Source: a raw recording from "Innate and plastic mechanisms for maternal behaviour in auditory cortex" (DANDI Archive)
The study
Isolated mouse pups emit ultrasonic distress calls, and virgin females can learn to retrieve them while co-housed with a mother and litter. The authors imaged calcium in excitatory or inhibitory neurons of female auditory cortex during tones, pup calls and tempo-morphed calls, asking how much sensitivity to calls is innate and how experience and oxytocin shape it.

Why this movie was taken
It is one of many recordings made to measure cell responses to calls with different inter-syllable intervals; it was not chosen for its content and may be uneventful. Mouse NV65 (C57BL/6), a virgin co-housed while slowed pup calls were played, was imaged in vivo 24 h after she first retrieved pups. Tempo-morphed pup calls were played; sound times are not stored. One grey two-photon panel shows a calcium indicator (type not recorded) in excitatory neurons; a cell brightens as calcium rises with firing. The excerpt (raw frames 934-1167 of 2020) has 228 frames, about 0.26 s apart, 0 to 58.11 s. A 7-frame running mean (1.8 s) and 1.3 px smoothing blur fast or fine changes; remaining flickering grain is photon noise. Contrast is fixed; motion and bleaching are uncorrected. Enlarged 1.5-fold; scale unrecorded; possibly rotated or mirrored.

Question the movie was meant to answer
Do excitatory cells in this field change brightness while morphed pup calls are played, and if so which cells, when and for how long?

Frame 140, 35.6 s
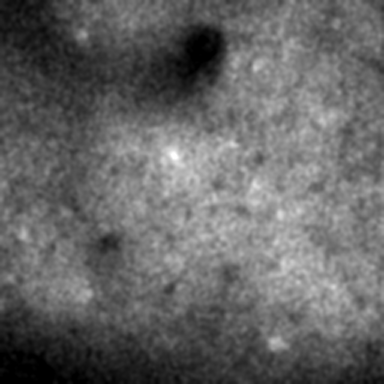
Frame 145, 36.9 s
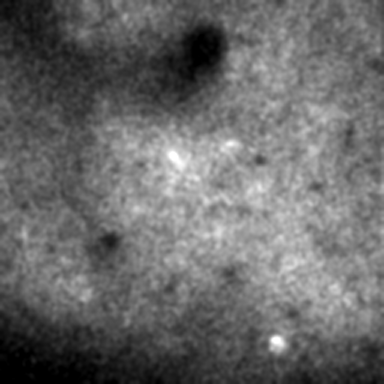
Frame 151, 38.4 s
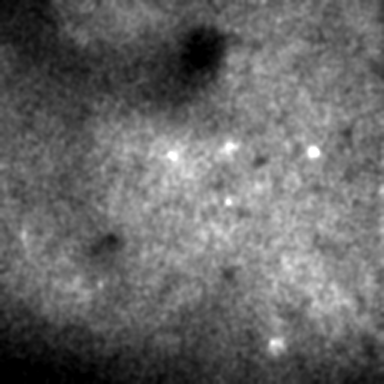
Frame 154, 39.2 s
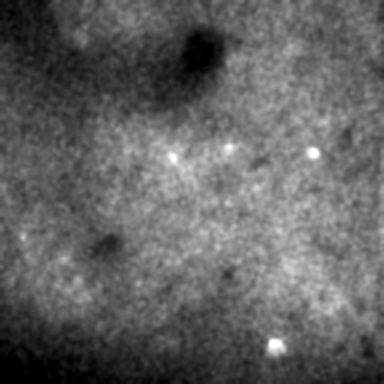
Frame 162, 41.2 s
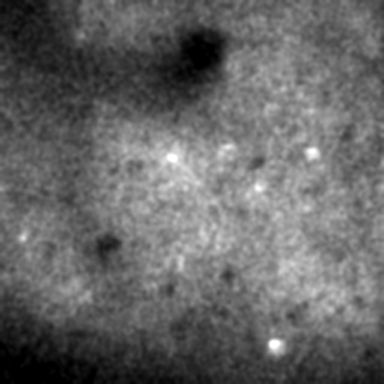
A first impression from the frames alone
The capillary-like dark spot becomes an oblique dash while the disc and arc are bright, and is rounder again after they fade. Seen: this dark spot is compact in most frames, elongates obliquely at 38.1-39.7 s, is still oblique at 41.2-41.5 s after the tissue has returned sideways, is fainter at 43.0 s and is compact again at 44.8 s. The disc and arc fade at about 41.5-42.5 s. The notes use the end of sideways movement to argue that the disc and arc are true transients. Inference: the spot may be a cross-section of a tilted capillary, so its shape could report depth, and a residual depth shift could outlast the sideways one. Local vessel change or blood flow is another possibility. A somewhat uneven spot at 33.0 s shows the link is not exclusive.

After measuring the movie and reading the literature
A lasting vessel change is mostly time averaging
A small dark vessel-like spot looked stretched for about two seconds mainly because about three odd frames were spread out by time averaging; what made those frames odd is unknown, and in a second recording that appears to show the same place, two neighbouring structures lit up while the spot stayed near round.

The question was whether a dark, probably vascular spot changed shape together with two brightening neighbours, an arc and a disc, so that their brightening might be a depth change. Two tests this needs cannot be run: there is no z-stack and no activity-independent channel. 

The dash is there, once. The registered axis ratio peaks at 1.46 at 39.2 s, against 1.28 at most outside the reported window. But it is brief. Each stored frame averages seven raw frames; inverting that average puts the elongation mainly in three frames, 151-153. Their mean has axis ratio 1.56; no other of 177 overlapping three-frame means exceeds 1.41. While the tissue was displaced and the disc was turning bright the spot was round (1.02). After it returned, with the disc still bright, it was 1.16, high but within the outside range (maximum 1.18). The averaging therefore made most of the apparent duration.

The comparison with rec_15981181, which appears to be the same field (correlation 0.94), speaks against a link. In 0 of 3 bright epochs (arc only, disc only, both raised) did the dash appear: 1.08, 1.06 and 1.17, with 1.07 when neither was bright. This is one epoch of each kind. It shows the structures can brighten without the spot changing; it does not exclude a depth contribution in the main movie, where axis ratio and disc brightness correlate at 0.37, largely through this one event (inference).

The cause of the three odd frames is not established. They coincide with the return of a 3-pixel displacement, along the same diagonal, which suggested movement. Tested, that fails as a general cause: only 1 of 17 displacement episodes in the two recordings shows the dash, larger displacements leave the spot near round, row bands are not unusually distorted, and simulated smear reaches only 1.08-1.15. Neighbouring discs did not stretch along that diagonal. Noise is possible: 28% of synthetic spots reach this axis ratio, and 11% this obliquity, somewhere in the movie, although at these exact frames only 2 and 0 of 400 do. A depth or tilt excursion lasting under a second also remains, untested; texture match to the mean was lowest at frame 150.

The record states that videos are unaligned and mentions no such event; the paper could not be opened. The nearest paper opened, PMC7318612, already uses dye-filled vessels with a reference stack to measure depth motion. Nothing new is demonstrated here. The result is a caution about one spot: three odd frames became an apparent two-second change.

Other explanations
1. Photon noise, picked out by eye: about 45%. For: 28% and 11% of synthetic spots do as much somewhere in the movie; no distortion of the surroundings. Against: at these exact frames 2 of 400 and 0 of 400; the spot's own maximum elsewhere is 1.41 in 177 means; coincidence with the jump.
2. Movement distortion within and between frames, with noise: about 25%. For: timing and direction. Against: 1 of 17 episodes, simulations too weak, no row distortion.
3. Depth or tilt excursion under about 1 s, specific to this vessel: about 15%. For: only this spot clearly changes; texture match to the mean is lowest at frame 150 (0.742 against 0.806 +/- 0.008), though lateral averaging also lowers it. Against: 1 of 17 episodes; three noisy frames; no z-stack.
4. Residual depth shift outlasting the sideways one and producing the disc and arc (the reader's idea): about 8%. For: texture match still low (0.776) at frame 156 while lateral shift is gone; frames 154-165 high-normal in shape (39 of 400 synthetic spots reach AR 1.16 and 20 of 400 oblique 0.13); main-movie correlations up to 0.37. Against: frames 157-168 texture ordinary (0.787); disc and arc brighten with a near-round spot in rec_15981181.
5. Vessel dilation or flow: about 2%. The change lasts about 3 frames.
Other or mixed: about 5%.

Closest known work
PMC7318612 (opened at passages) is the nearest: dye-filled vessels serve as an inactive marker and a reference stack gives z-motion in behaving mice. Same: vessel structure as a depth reporter. Differs: positive dye contrast and a z-stack, not one dark spot. Left as new: nothing demonstrated; only an untested idea that an unlabelled vessel's shape could serve. PMC5559509 and PMC6305597 (abstracts only, not opened): movement artefacts and lateral correction in two-photon imaging. PMC7677212: tried, not available.

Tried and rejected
My first preference, movement as the main cause, is withdrawn: 1 of 17 displacement episodes, no row distortion, simulated smear at most 1.15. Common stretching of ten dark spots: not found. Step size against elongation: r = 0.03 and -0.02. Lasting texture change at frames 157-168: not found. Processing: the running mean did lengthen the event; projection is not involved (single plane); the excerpt hides other events in 2020 raw frames; 8-bit compressed data limit the inversion, which reproduces averaged frames to 0.17 grey levels, a consistency check only. The 177 three-frame means overlap and are not independent.

